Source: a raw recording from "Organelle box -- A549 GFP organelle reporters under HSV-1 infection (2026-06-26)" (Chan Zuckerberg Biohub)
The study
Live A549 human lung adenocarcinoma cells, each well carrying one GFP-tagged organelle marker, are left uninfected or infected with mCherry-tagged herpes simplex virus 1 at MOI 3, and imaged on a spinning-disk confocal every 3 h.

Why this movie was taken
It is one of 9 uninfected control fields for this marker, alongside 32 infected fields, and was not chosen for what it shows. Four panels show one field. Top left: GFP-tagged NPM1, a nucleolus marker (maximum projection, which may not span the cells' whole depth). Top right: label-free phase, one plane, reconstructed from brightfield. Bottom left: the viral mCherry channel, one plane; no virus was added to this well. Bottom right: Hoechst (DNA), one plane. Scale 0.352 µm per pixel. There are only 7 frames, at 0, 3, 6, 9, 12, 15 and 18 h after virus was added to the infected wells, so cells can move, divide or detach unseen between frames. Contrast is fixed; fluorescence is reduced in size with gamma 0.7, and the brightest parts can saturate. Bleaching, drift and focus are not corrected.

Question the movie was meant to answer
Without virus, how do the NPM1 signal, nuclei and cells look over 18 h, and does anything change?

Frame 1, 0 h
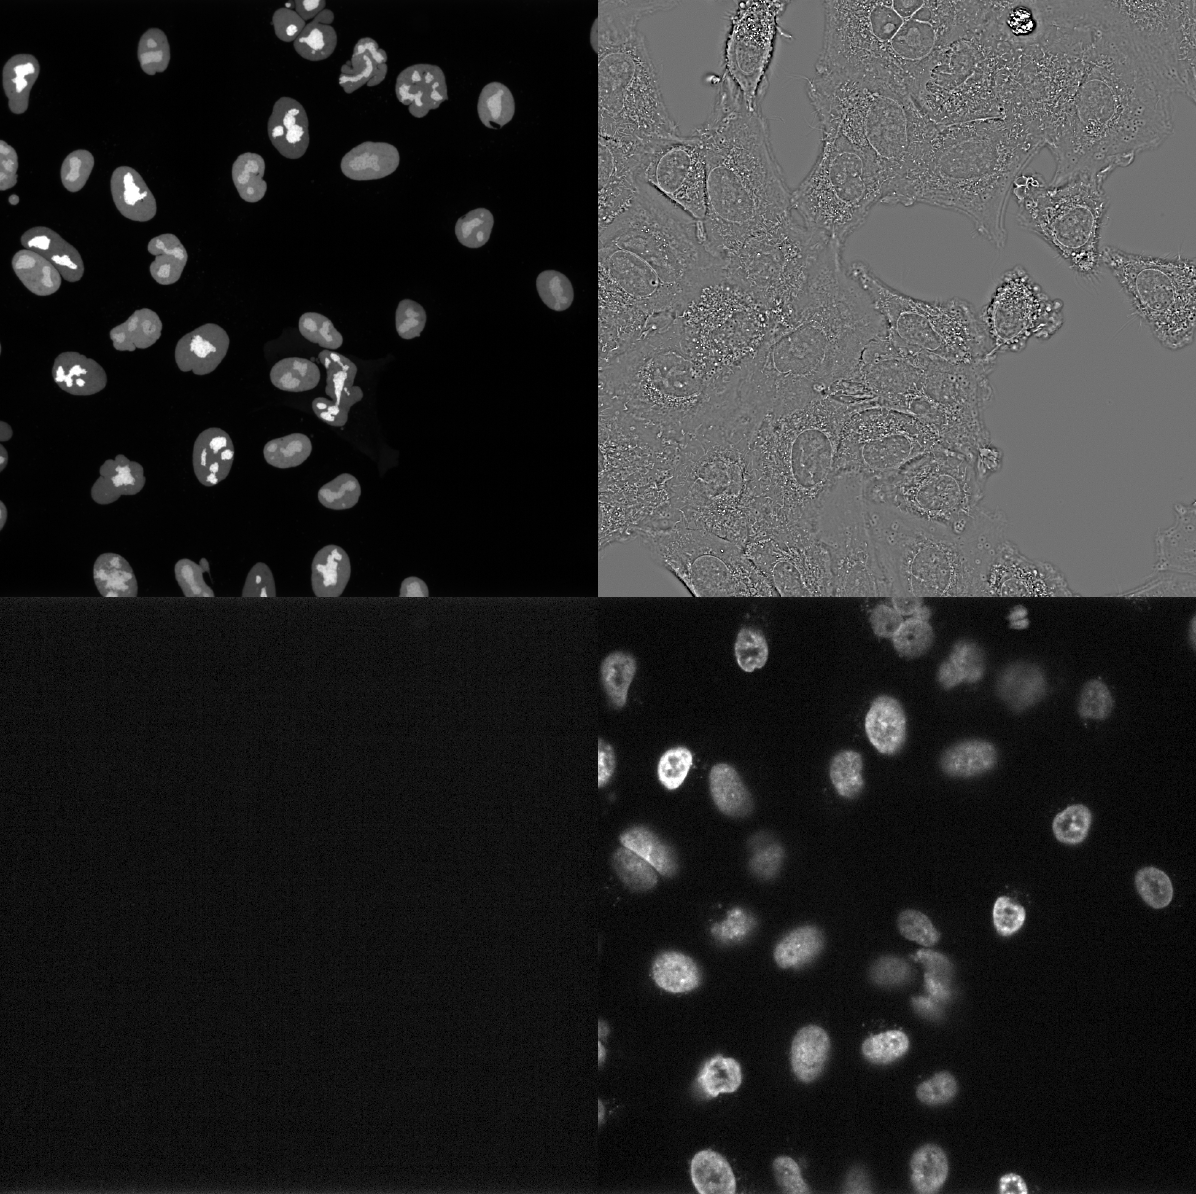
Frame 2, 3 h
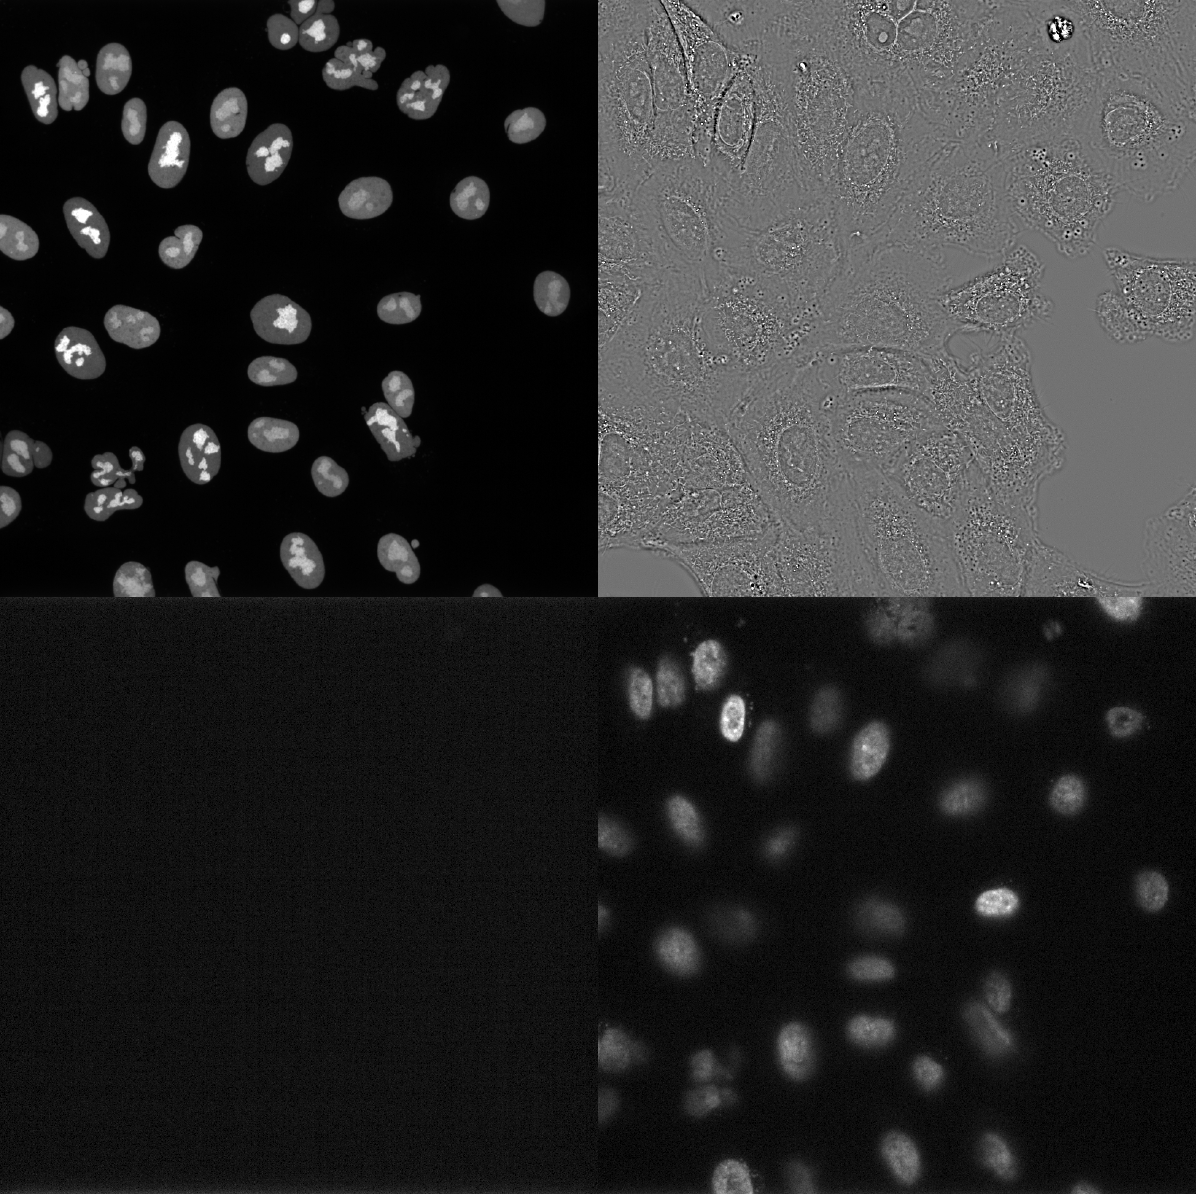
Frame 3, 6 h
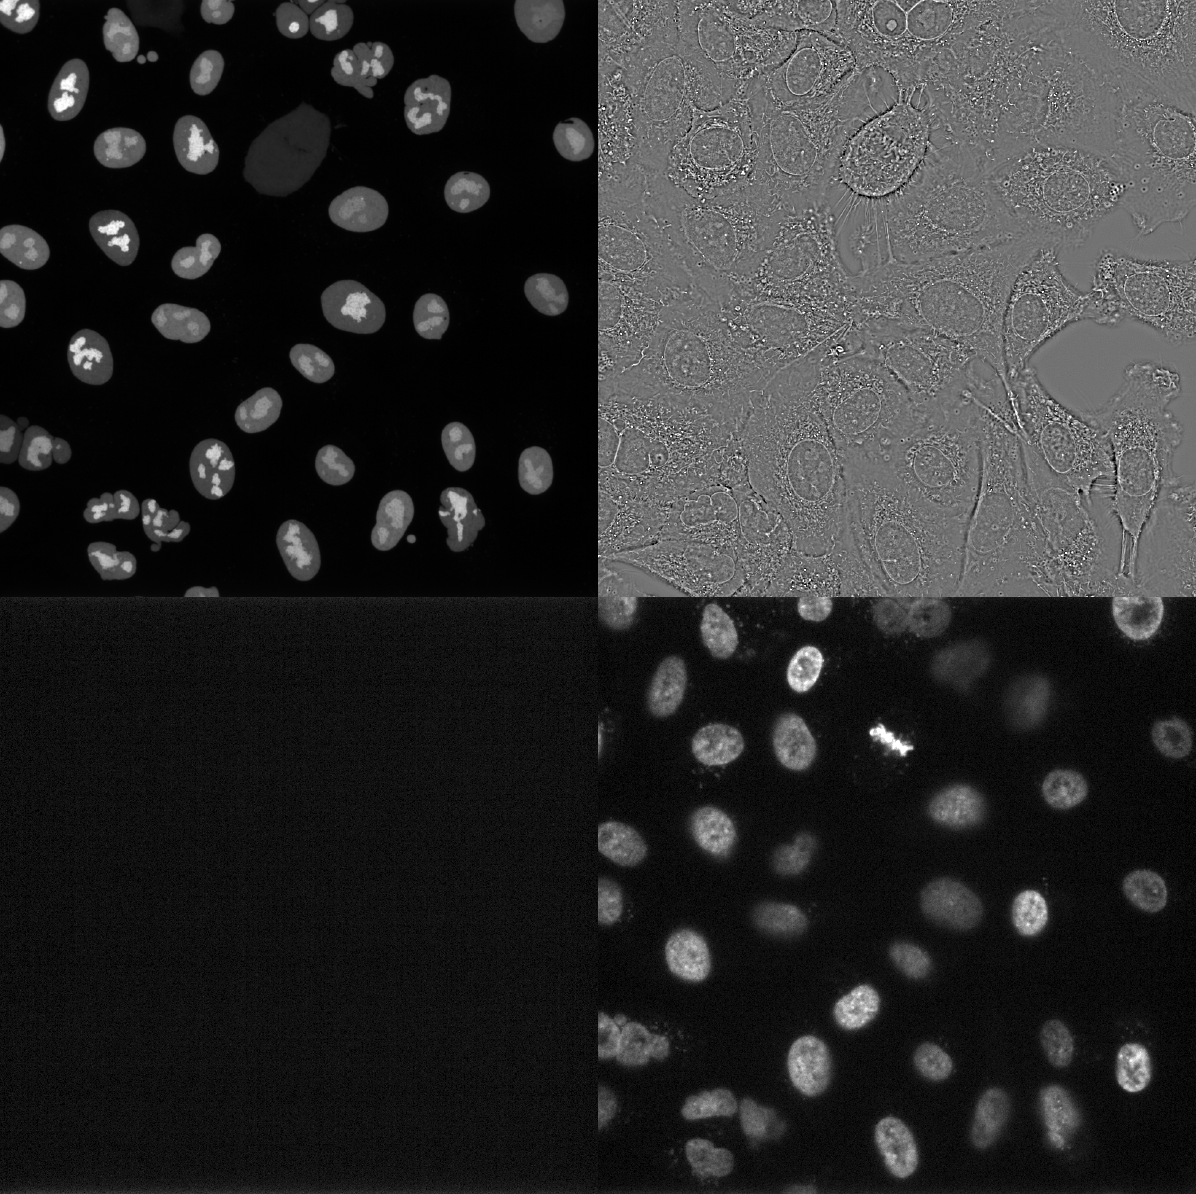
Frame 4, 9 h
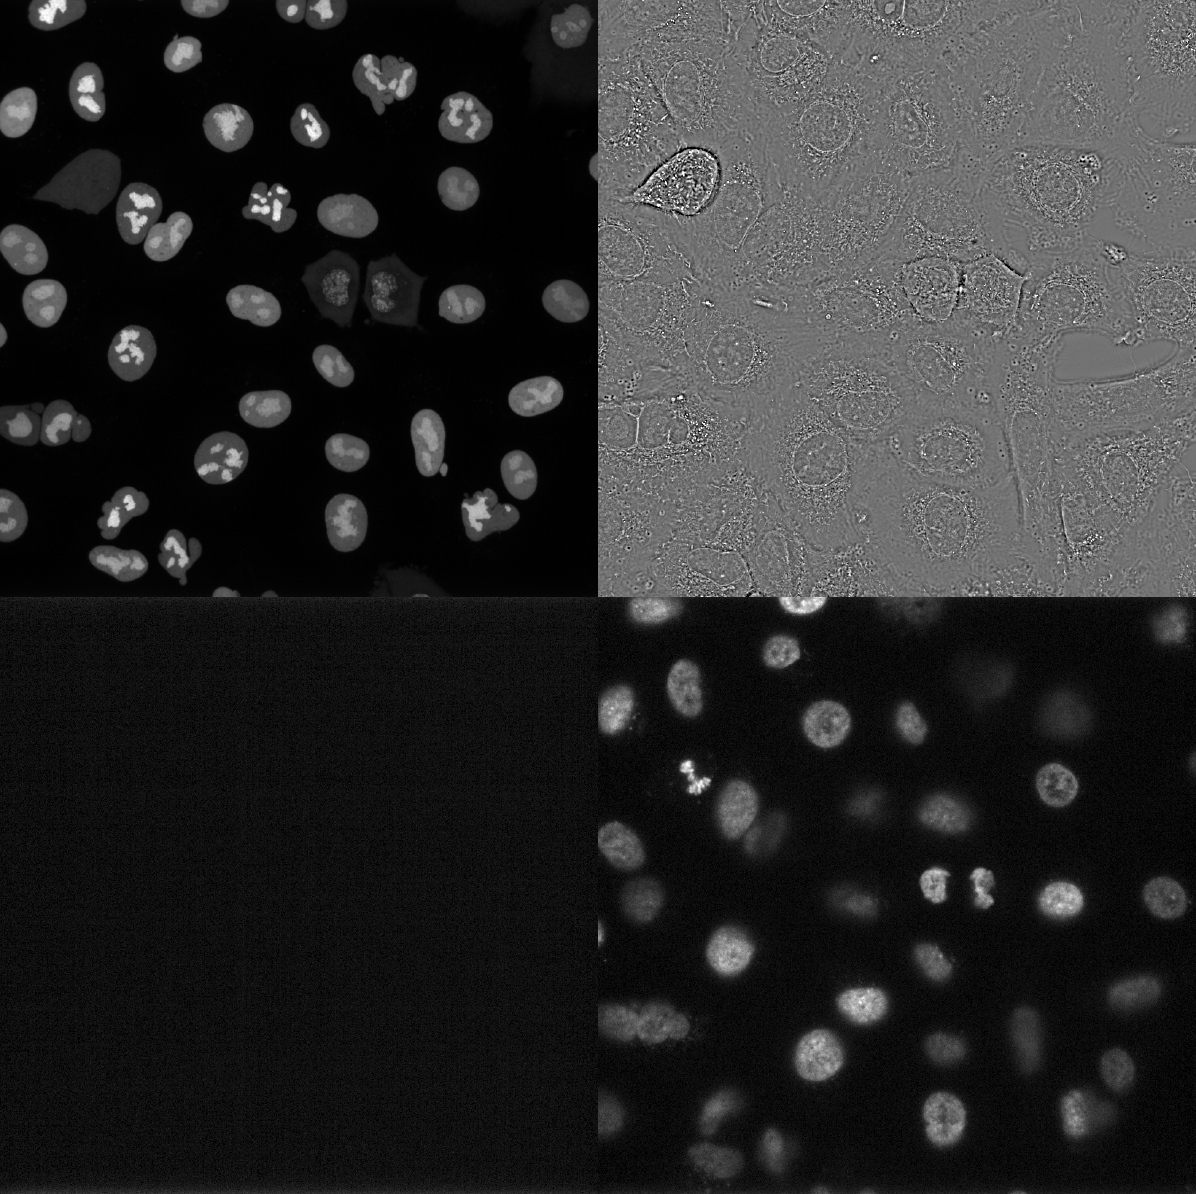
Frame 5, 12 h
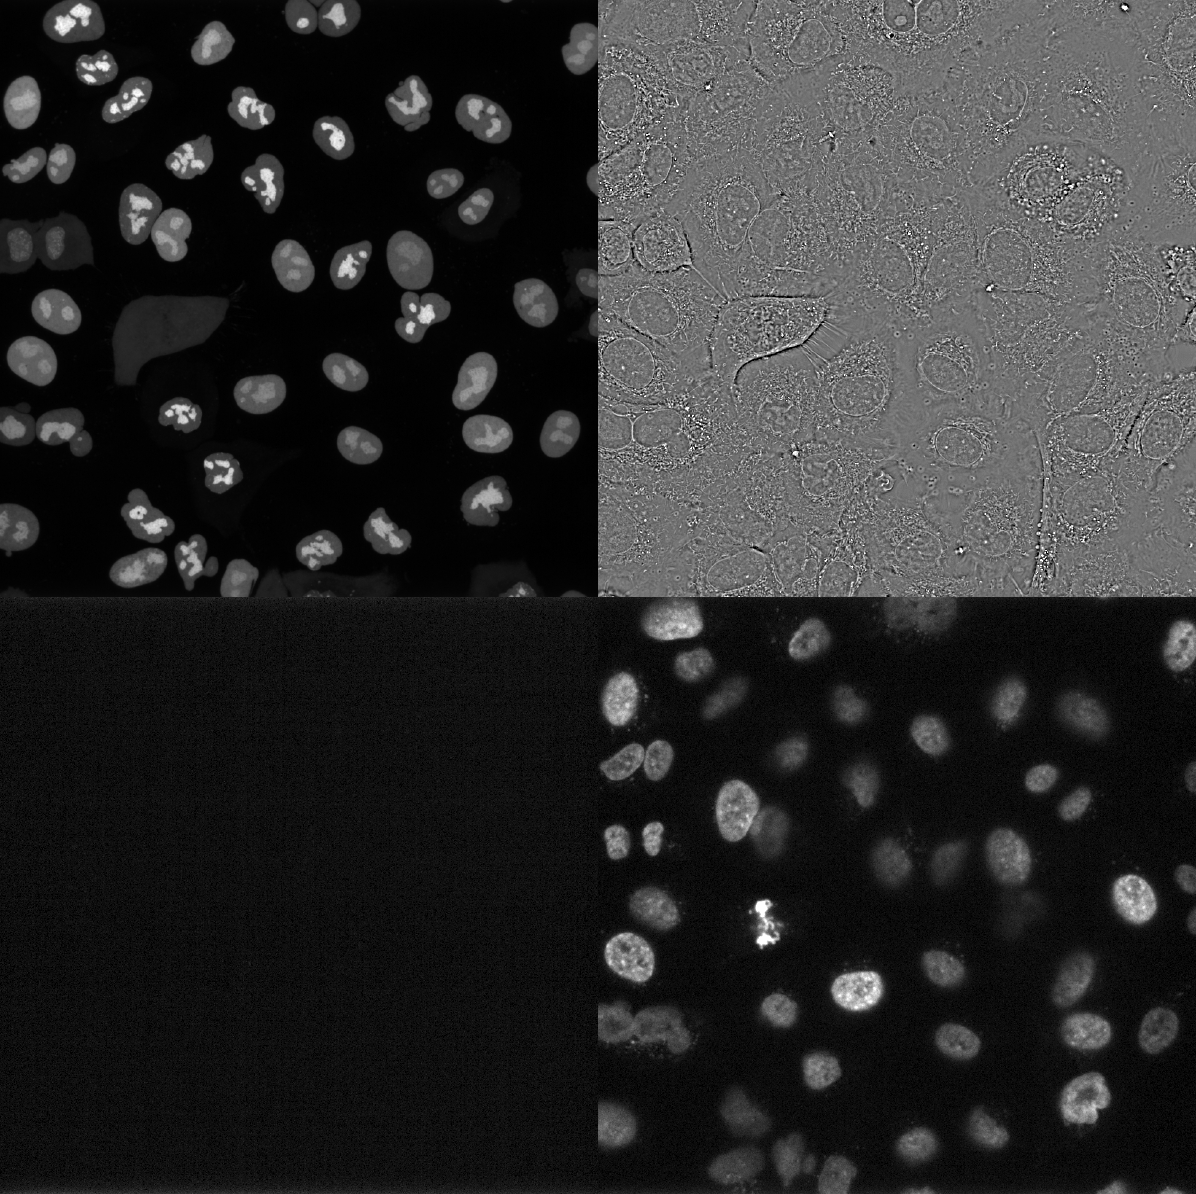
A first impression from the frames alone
Nuclei with the brightest nucleoli do not seem to have a brighter nucleoplasm, so the cell-to-cell difference may lie in NPM1 partitioning as well as in tag expression. Seen: nuclei with very bright nucleoli have a nucleoplasm that looks similar to, or darker than, that of weak-nucleolus neighbours, most plainly at 15-18 h. Tag expression alone, scaling everything equally, should raise both. Established: NPM1 condenses with rRNA and ribosomal proteins, and in such mixed condensates the dilute phase need not follow total level simply. Inference: either extra NPM1 goes mainly into nucleoli (buffering), or the weak-nucleolus cells hold a different state, such as less rRNA synthesis or altered NPM1 oligomerisation. My notes blamed expression, which may be incomplete. Gamma, saturation, nuclear height and projection could distort the comparison.

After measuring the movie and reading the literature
Two lasting kinds of nucleolar NPM1 labelling coexist
In four uninfected fields the tagged nucleolar protein NPM1 shows two separate patterns, strongly concentrated in nucleoli over a dim background or weakly concentrated over a brighter one, and 185 of 193 followed nuclei kept one pattern; a mixed cell line is the likeliest but untested cause.

What could not be tested comes first: how the line was made, untagged NPM1, rRNA synthesis and raw stacks. The cause below is therefore inferred, and the counts come from four fields of one control well.

The reader saw that bright nucleoli did not go with a brighter nucleoplasm. Measured after undoing the gamma, the nucleoplasm of those nuclei is in fact darker, in 4 of 4 fields at 18 h and already at 0 h. Nuclei do not form a gradient. Their nucleolus-to-nucleoplasm ratio has modes near 1.8 and 4.3 at 18 h, with 7 of 154 nuclei between. Monotonic display scaling cannot reverse an order, saturation lowers rather than creates the contrast, and haze in a maximum projection should brighten the nucleoplasm near bright nucleoli. Projection does distort the absolute ratios.

Tag amount alone fails: both classes appear with the same split in 4 of 4 bins of mean GFP. It is not irrelevant, since high-ratio nuclei carry more GFP in 3 of 4 fields. The low class scales almost proportionally; the high class is sublinear, which could be partial buffering or noise.

The classes last. 185 of 193 tracked nuclei stay in one class, as do all 20 followed for 18 h. Three nuclei seem truly to lose or regain nucleolar NPM1, perhaps around mitosis. In 7 of 7 clean divisions the sisters match, five low pairs and two high. With neighbours already agreeing 64% of the time, that is only suggestive of inheritance. Cell-cycle position and passing stress are unlikely as the main cause.

The best-supported explanation is a mixed reporter line whose two subpopulations retain tagged NPM1 differently (about 0.6). Against it, high-class nuclei are more often lobed and their nucleoli have slightly more phase contrast, so a lasting difference in cell state remains possible (about 0.2). A twofold allele dose does not fit, as mean GFP is similar.

The nearest paper I opened shows that GFP-tagged mutant NPM1 localises according to its mix with endogenous protein (PMC5383266); another shows truncation lowering partition in droplets. What is left as new is the presence of two lasting classes at matched tag level in this line. Published NPM1 titration, as restated in a check, is one continuous rise.

Both arms can be seen, less cleanly, in two infected fields at 0 h. Averages of nucleolar NPM1 in this line therefore probably mix two populations, and nuclei are better classed at 0 h before comparing conditions.

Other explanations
1. Lasting cell-state difference with identical tagged protein (rRNA output, NPM1 modification or oligomerisation, untagged NPM1 level): about 0.2. For: more lobed nuclei; nucleolar phase contrast 4.3 vs 3.4 grey levels, p=9e-5, n=231 and 162 nucleus-frames, though masks come from GFP and are cleaner in the high class. Against: near-empty gap, 185 of 193 tracks do not switch, nucleolar area fractions are similar (0.41 vs 0.35).
2. Admixture of a differently made NPM1 reporter or contaminating line: about 0.1. Fits the same evidence; not separable here.
3. One continuous buffering curve: about 0.04. Against: both classes at the same mean GFP in 4 of 4 bins. Partial buffering inside the high class remains possible, but measurement noise also flattens its slope.
4. Cell cycle or passing stress: about 0.03. Against: 20 of 20 tracks stable for 18 h; newborn sisters in both classes. For: 3 nuclei apparently changed, and telophase nuclei read low for a time.
5. Display, projection, focus or nuclear height: about 0.03. Gamma and saturation cannot reverse an order. Haze from bright nucleoli in a maximum projection should brighten, not darken, their nucleoplasm. Thin nucleoli could lower K but would give a continuum. Absolute K is distorted and raw stacks were not available.

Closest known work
- Nearest opened: PMC5383266 (passages). GFP-tagged AML-mutant NPM1 localises according to its ratio to endogenous NPM1, attributed to hetero-oligomers. Same: which NPM1 forms are mixed changes tag location within a culture. Differs: transfected mutants and cytoplasmic location. Left as new: two lasting nucleolus/nucleoplasm classes at matched tag level in this reporter line.
- PMC5827731 (passages): truncated NPM1 enters SURF6-N droplets 7-10-fold less; cited phosphomimetics partition less into the nucleolus. Same: molecular form sets partition. Differs: in vitro or engineered.
- PMC8289413 (passages): models heterotypic condensates and restates Riback 2020, where nucleoplasmic NPM1 rises with total. Same: no simple buffering. Differs: one continuous curve. I could not open Riback (guessed id PMC7733533).
- PMC9349041 (searched inside): no NPM1 passage.
- Not opened, search openings only: PMC5133708, PMC13663732, PMC5838202.

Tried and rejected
- Change of class fractions in the filtered data: part of the low-K excess at 0 h came from dropping saturated bright nuclei (49% of high-K nuclei at 0 h).
- Lobing as the cause: round nuclei split identically.
- Hoechst as covariate: one plane, varying focus, inconsistent sign.
- Automatic sister pairs (34 of 39 concordant): included long-standing neighbours; replaced by 7 divisions checked by eye. Telophase pairs #2, #14, #24 were not counted because NPM1 was still reassembling; the nucleus at #2's position a frame earlier looked high-K while the pair read low.
- My first statement that most of the 9 exceptions were mislinks: corrected after enlarging them.
- Faster loss of the low class on infection: low-K nuclei drop to about 1.1-1.4 by 3 h and high-K nuclei usually stay above 2, but starting K differs and only 35 were tracked, so not claimed.

